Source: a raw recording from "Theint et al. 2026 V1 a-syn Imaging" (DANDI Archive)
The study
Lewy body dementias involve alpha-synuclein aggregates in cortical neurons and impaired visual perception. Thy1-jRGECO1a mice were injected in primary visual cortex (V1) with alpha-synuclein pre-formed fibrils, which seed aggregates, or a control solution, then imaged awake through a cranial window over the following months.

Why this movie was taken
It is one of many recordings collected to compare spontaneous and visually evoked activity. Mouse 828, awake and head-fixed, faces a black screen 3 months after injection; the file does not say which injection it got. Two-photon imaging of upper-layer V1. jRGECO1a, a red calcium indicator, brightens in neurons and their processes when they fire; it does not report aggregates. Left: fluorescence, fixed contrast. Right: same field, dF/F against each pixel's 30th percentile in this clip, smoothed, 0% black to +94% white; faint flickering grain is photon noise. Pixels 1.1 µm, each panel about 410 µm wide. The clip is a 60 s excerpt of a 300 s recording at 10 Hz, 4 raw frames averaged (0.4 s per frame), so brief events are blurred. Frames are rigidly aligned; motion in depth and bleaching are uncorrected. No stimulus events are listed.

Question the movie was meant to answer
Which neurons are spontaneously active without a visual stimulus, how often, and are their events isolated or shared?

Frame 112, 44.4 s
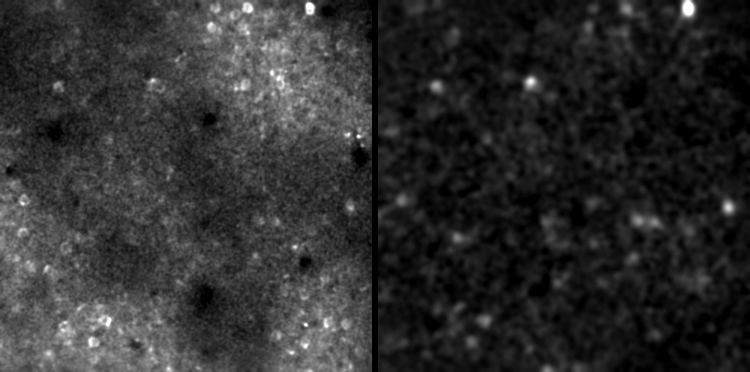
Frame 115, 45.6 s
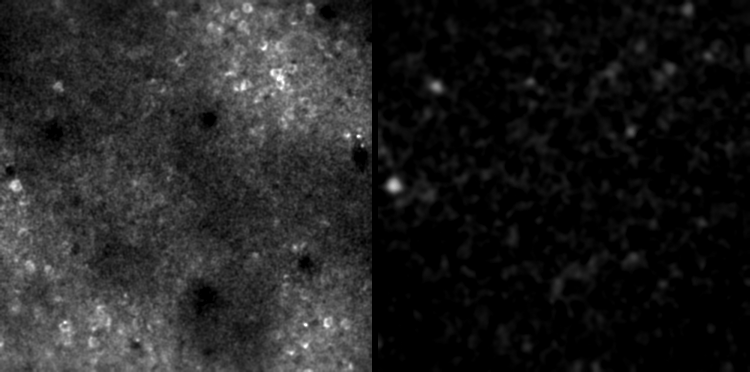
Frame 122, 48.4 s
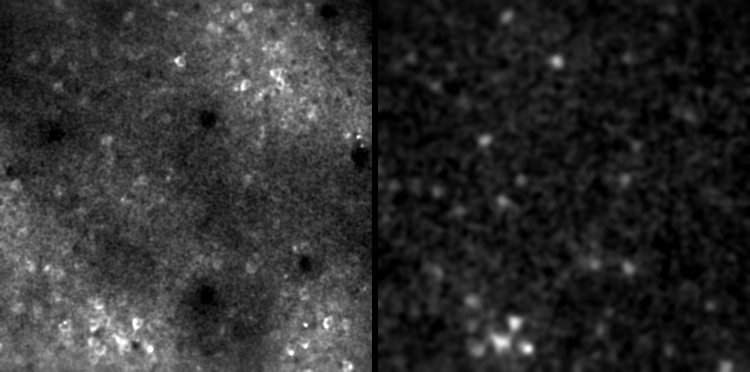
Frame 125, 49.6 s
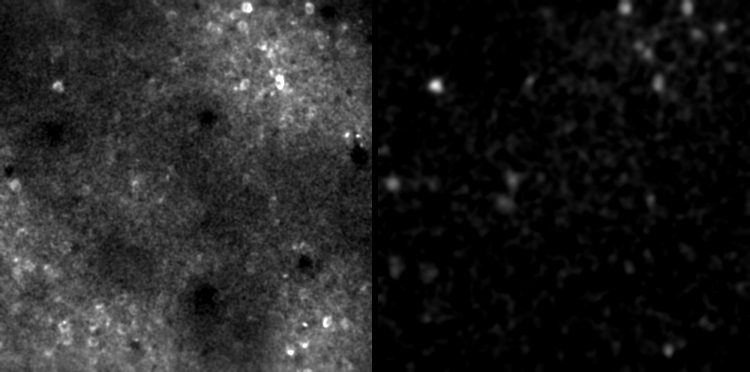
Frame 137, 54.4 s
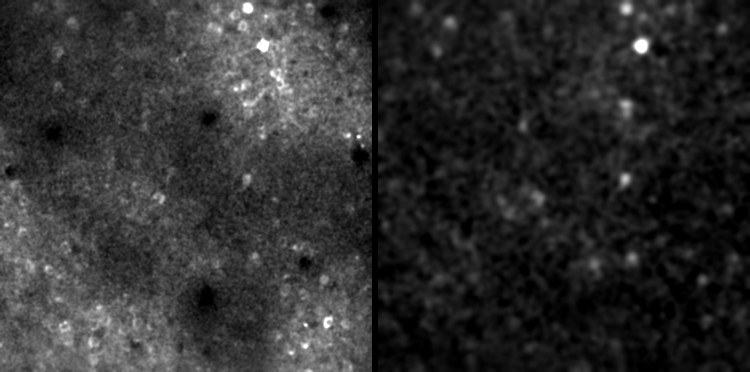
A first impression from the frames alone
Two widely separated neurons share most burst times over about 13 s, sometimes with the distant cell peaking one frame earlier. Seen: both rise at 42.0 s, are dark at 43.2 s and return at 44.0 s. The distant soma then peaks at 46.4 s and the corner-vessel soma at 46.8 s, then at 49.6 s and 50.0 s, and both are raised at 54.8 s. The distant cell's 45.2 and 56.0 s bursts and the corner cell's 53.6 s burst are exceptions. Inference: a passing depth shift should not give a repeated one-frame lag, so a shared input or ensemble with a short, biased delay is possible. The notes record only the first two coincidences. The sample is small, and both cells are among the most active, so chance overlap is a real rival.

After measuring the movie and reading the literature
Two distant neurons loosely co-active, no fixed lag
Two very active neurons about 290 µm apart in one mouse's visual cortex brighten within 0.4 s of each other more often than time-shifted data predict, in this clip and in a second clip of the same cells, but neither reliably leads.

What could not be tested comes first. The claim of a biased delay needs the 10 Hz, 300 s recording; only 60 s at 0.4 s per frame was available. The cause of shared drive needs running or pupil data, and there were none. Within the window the reader chose, co-activity is not clearly above chance (r=0.15, p about 0.25; coincidences 6 of 7 against 3.8, p=0.056).

The cells and listed times are right: two somata 290 µm apart, with bursts as described. But V has a further peak one frame ahead of D at 46 s, the 53.6 s "exception" has a small D peak, and shared events also occur at 20.4 and 33.6 s with zero lag.

Over the whole clip 8 of 14 D bursts are matched within a frame, against 2.95 expected (p=0.013). Raw r=0.47 overstates the link: both cells ramp up alongside a slow change in pixels holding no detected cell, which may be depth drift or neuropil. After removing that and the global signal, r=0.24 (p=0.007). The image does not change at the shared bursts, so these are not depth jumps.

In a second clip of the same cells, under gratings, 9 of 16 D bursts are matched against 4.1 (p=0.013). The 4 s stimulus rhythm weakens this: keeping the rhythm, the event test gives only p=0.13, although the correlation exceeds all 14 rhythm-preserving shifts. The lag does not repeat: three +1, three -1, three 0.

Whether the pair is special depends on the measure. By correlation it is ordinary, with 5.7% of 5,477 far pairs at or above its high-passed value against 2.3% in shifted data. By events it is the only one of 131 far pairs of twice-active cells to reach its own level in both clips, which counts against calling it wholly ordinary.

Could processing produce it? Averaging four raw frames merges events within 0.4 s and makes one-frame lags unreliable; V's clipped pixels in seven frames can move a peak. Neither creates repeated coincidence. A 60 s excerpt does inflate the risk of a lucky pair.

I favour loose, zero-centred co-activity from shared state or common input (about 75%), chance about 20%, directed coupling about 3%. Seen: coincidence, in one pair of one mouse, two clips. Untested: mechanism. The nearest paper opened, PMC8376248, already describes V1 cells coactive above shifted data and recurring across sessions, leaving only this example as new. The preprint could not be opened and the injection is unknown, so nothing here bears on alpha-synuclein.

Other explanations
1. Chance overlap of two very active cells (ranks 1 and 2 of 125), picked by eye. For: window alone p=0.06-0.26; in this clip 15 of 771 event-rich far pairs pass the same test, about 10 expected; in gratings the cycle-preserving event test fails (p=0.13). Against: the preselected pair repeats, rank 1 of 131. About 20%.
2. Slow depth or plane drift behind the joint rise after 33-40 s. For: the leading slow component of quiet pixels follows both slowed traces (r=0.83, 0.68), though neuropil could also produce it. It inflates raw r=0.47, which falls to 0.24 after regression. Against for individual bursts: no image change, and r remains above shifted data.
3. Directed or delayed coupling, D leading. Against: adjacent-event lags in gratings are three +1, three -1, three 0; lag asymmetry unremarkable in both clips and not carried over across pairs (r=0.03). For, weakly: three of the matched D peaks in this clip have a V peak one frame later against one with V a frame earlier, and in gratings the high-passed correlation is also slightly higher at +1 than at -1 (0.18 against 0.14). About 3%.
4. Field-wide neuropil. Against: ring subtraction; global correlation 0.16 and -0.01. Own-ring correlations of 0.36-0.37 leave a minor contribution possible.
5. Common grating drive in the second clip. For: 26% (D) and 10.5% (V) of power near the 4 s cycle against 4% expected; event test p=0.13 with cycle kept. Against: zero-shift r=0.28 exceeds all 14 cycle-preserving shifts (max 0.21), a floor of p=1/15.

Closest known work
PMC8376248 (opened at passages), Perez-Ortega et al. 2021, nearest: awake mouse V1 layer 2/3, spontaneous and grating-evoked. Functional links are pairs coactive above circular-shift surrogates; many ensembles persist across sessions. Same: area, state, test logic, recurrence. Different: GCaMP6, ensembles rather than one pair. Left as new: only this example in a jRGECO1a mouse of unknown injection.
PMC8643497 (opened at passages): striatal fibril seeding, somatosensory layer 2/3; pairwise correlations unchanged at rest, raised during whisking. Different area and seeding site.
PMC4725109 (not opened, abstract only): distance among factors in pairwise noise correlations, cat V1.
PMC5519560 (not opened, abstract only): neuropil fluctuations coherent across mouse V1.

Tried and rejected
Cannot be run: the 10 Hz, 300 s cross-correlation the first reader proposed; a behavioural regression; a stimulus-time regression (onsets not in the file).
Rejected: fixed one-frame lag. Window-only correlation.
Mixed: light deconvolution gives zero-lag r=0.24, p=0.029, but its largest value has V leading by 3 frames (0.42). Exact-frame coincidence in gratings 3 against 1.4, p=0.15.
Artefacts: residual rigid shift at most 0.4 px, r 0.10-0.15 with the traces. Population burst: active cells at shared events 2-15, mean 6.2, SD 3.2. Display saturation: V exceeds 5% saturated pixels in 7 frames, at most 31%, all at its tall bursts; D in one frame, 8%. It lowers heights and can shift a clipped peak by a frame, but cannot create coincidences.
Automatic registration failed, replaced by brute force.

